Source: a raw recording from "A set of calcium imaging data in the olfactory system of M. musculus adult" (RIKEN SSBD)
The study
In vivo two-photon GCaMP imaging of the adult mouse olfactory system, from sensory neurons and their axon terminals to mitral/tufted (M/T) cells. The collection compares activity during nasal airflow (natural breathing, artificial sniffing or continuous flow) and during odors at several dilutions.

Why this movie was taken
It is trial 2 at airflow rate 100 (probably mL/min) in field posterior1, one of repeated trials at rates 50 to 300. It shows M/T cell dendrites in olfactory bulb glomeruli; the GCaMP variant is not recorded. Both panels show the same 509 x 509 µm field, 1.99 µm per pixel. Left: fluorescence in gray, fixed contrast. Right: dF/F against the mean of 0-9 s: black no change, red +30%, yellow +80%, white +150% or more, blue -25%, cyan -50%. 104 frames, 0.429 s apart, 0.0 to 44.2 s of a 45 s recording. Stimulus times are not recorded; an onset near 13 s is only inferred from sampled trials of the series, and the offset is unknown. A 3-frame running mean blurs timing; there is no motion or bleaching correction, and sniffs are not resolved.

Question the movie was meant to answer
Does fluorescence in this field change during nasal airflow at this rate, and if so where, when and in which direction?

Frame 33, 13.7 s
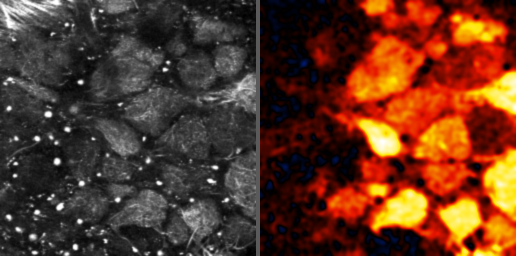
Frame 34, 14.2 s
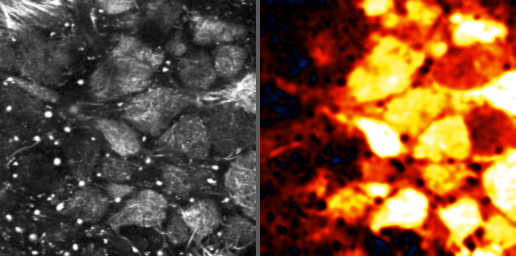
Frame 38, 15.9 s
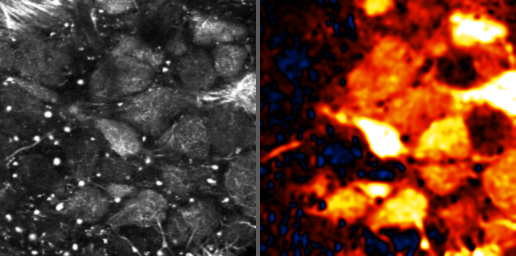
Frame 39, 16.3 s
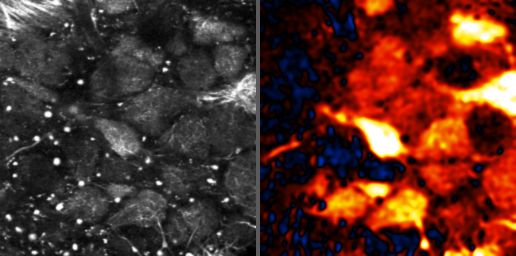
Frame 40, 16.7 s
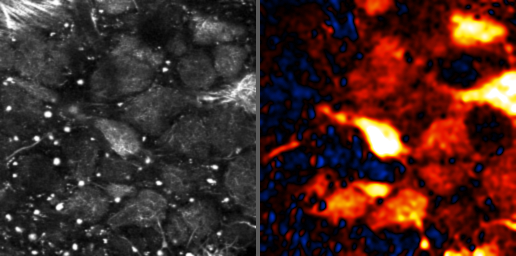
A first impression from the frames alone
Three-phase response ending in an elevation that outlasts the airflow response. Seen: this tuft rises to about +27% by 14.2 s, falls slightly below baseline almost to its borders from about 17 to 24 s, then rises from about 26 s to about +15% near 30 s. It is still up at 44.2 s after one partial pause. The after-phase lasts longer than the roughly 11 s response. The changes fill the tuft, while the touching partner follows only weakly and at other times. The notes say the sequence recurs in three repeat trials. Known: release from periglomerular inhibition, off responses and persistent M/T activity are all possible. Inference: residual GCaMP decay cannot explain a late rise, so new drive or disinhibition is likely.

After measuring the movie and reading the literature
One smell-center stays brighter after airflow response ends
In one mouse's olfactory bulb, one cluster of output-cell dendrites grew on average 7 to 10% brighter after most of the response to nasal airflow had ended, and stayed above its starting level for the remaining 17 to 19 seconds in six of six recordings; the cause is untested.

The tests that would settle the cause cannot be run here: there is no trial without airflow, no calcium-insensitive channel, no recording of sensory terminals and no stimulus trace. What follows is one field, presumably one mouse.

Mitral/tufted dendrites in many glomeruli brighten strongly near 13 s. One round tuft beside the bright edge neuropil behaves differently. In the main movie it peaks at +31%, averages -4% from 17 to 24 s, crosses +4% near 26 s and reaches +15.6% at 29.6 s. The late rise recurs in six of six movies. From its start to the end, 251 of 251 frames lie above zero and 239 above two baseline SDs; the mean is 7-10%. It declines, and by the last frame ranges from +2.4 to +11.1%.

The late rise is the tuft's own light: it stops at the border, while the neighbouring gap stays near zero. The dip is negative in six of six but small, and in 100_3 no frame passes -2 SD before haze correction. The early rise is the weakest phase. The gap gains nearly as much light, and subtracting it leaves 5-13% in five trials and nothing in 50_1. 'Three-phase' is therefore too strong; suppression followed by after-activity is safer.

A repeatable sideways step at about 16-19 s could suggest a focus change. It ends about 7 s before the rise, a simulated shift changes the tuft by under 1%, and texture is alike in dip and rise. An axial effect is not excluded. Averaging, blur and baseline choice could shift timing or size, not create a rise bounded by one tuft in repeated trials.

Strongly driven tufts mostly drop near 24 s, so this resembles an off-type response; that airflow stops then is inferred. The reader is right that indicator decay cannot explain a rise from below baseline. Disinhibition is untested. Across tufts, deeper dips tend to precede larger rises in five of six movies, never significantly; within this tuft the trend is opposite. Tuft H dips six times but rises late only twice, whereas tuft G shows both in five of six. Some excited tufts also rise late. Published imaging links M/T suppression to reduced glutamate input, so sensory rebound is at least as plausible.

The nearest paper opened describes odor-offset responses in juxtaglomerular neurons (PMC3578271); suppression by clean air is also known. What may be new is the roughly 17-s duration in M/T dendrites after airflow. The likely source paper was not opened and may plot these trials.

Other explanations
1. Inherited from sensory axons: tonic input suppressed, then rebounding. For: M/T suppression nearly always accompanied by reduced glutamate input (PMC8059884). Against: no terminals imaged here. About 42%.
2. Bulb disinhibition or rebound. For: dip then rise; tuft G (x82, y150) shows dip below -2% with late rise above +5% in 5 of 6 movies; across 17 tufts deeper dips tend to go with larger late rises in 5 of 6 movies (rho -0.31 to -0.43), though none is significant (p 0.08-0.23) and 50_1 shows none. Against: within the target the trend is opposite (rho +0.6, deeper dip with smaller rise, p 0.21, n 6); tuft H dips in all six but passes +5% late in only 2; tufts C and F, which are mostly excited, also show late rises. About 38%.
3. Axial focus change. For: a repeatable sideways step in every movie. Against: complete about 7 s before the rise, simulated lateral shift <1%, texture alike in dip and rise. No red channel. About 10%.
4. Post-stimulus breathing or state change. For: up to 10 of 17 tufts exceed +5% late in 300_4 and 8 of 17 in 100_1. Against: only 1 of 17 in 50_1 and 3 of 17 in 100_2; surround near zero. About 7%.
5. Random fluctuation: six of six at one timing; about 1%.
6. Slow indicator decay: excluded for a rise from below baseline.
7. Haze: explains much of the early phase, not the late rise.

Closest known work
Nearest opened: PMC3578271 (passages). In vivo two-photon imaging finds OFF responses timed to odor offset, and inhibited responses. Same: calcium rise after stimulus end. Differs: juxtaglomerular neurons, odor, transient.
PMC8059884 (passages): M/T suppression accompanied by reduced glutamate input; some glutamate increases outlast odor. Differs: odor; no dip-then-long-rise in passages read.
PMC6597857 (passages): M/T cells suppressed by clean-air inhalation. Differs: single inhalations, no late rise in passages read.
PMC8127944 (passages): cites inhibition-induced rebound in tufted cells and allows 1 s after a plume. Differs: short, odor.
PMC3610170 (passages): apparent glomerular M/T offset responses with sniff bursts in awake mice. Differs: sniff-driven.
PMC7378796 (passages): sniff-locking, no offset result read. PMC5719977 (passages): nothing relevant read.
Odor-afterimage work by Patterson et al. is a lead from memory, not opened.
Left as possibly new: after airflow, without a recorded odor, a rise of about 17 s or more in M/T dendrites of one glomerulus that had been suppressed.

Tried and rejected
Lateral shift as cause rejected. Haze as cause of the late rise rejected (gap near zero), accepted for much of the early rise. Dip depth as predictor: inconclusive; non-significant trend for rebound across tufts in 5 of 6, opposite trend within the target. My first draft wrongly called this no relation. Could the processing have made it? The 3-frame mean blurs times by about 0.4 s; blur can mix neighbours, but the gap stays near zero; baseline choice cannot create it because 0-12.5 s is flat (SD 1.4-2.3%); the unsubtracted offset changes percentages, not sign; the gray panel agrees. The target was selected in the main movie; the other five are independent checks. Late searches were refused; 200_2 and 200_4 not opened (five-movie limit).

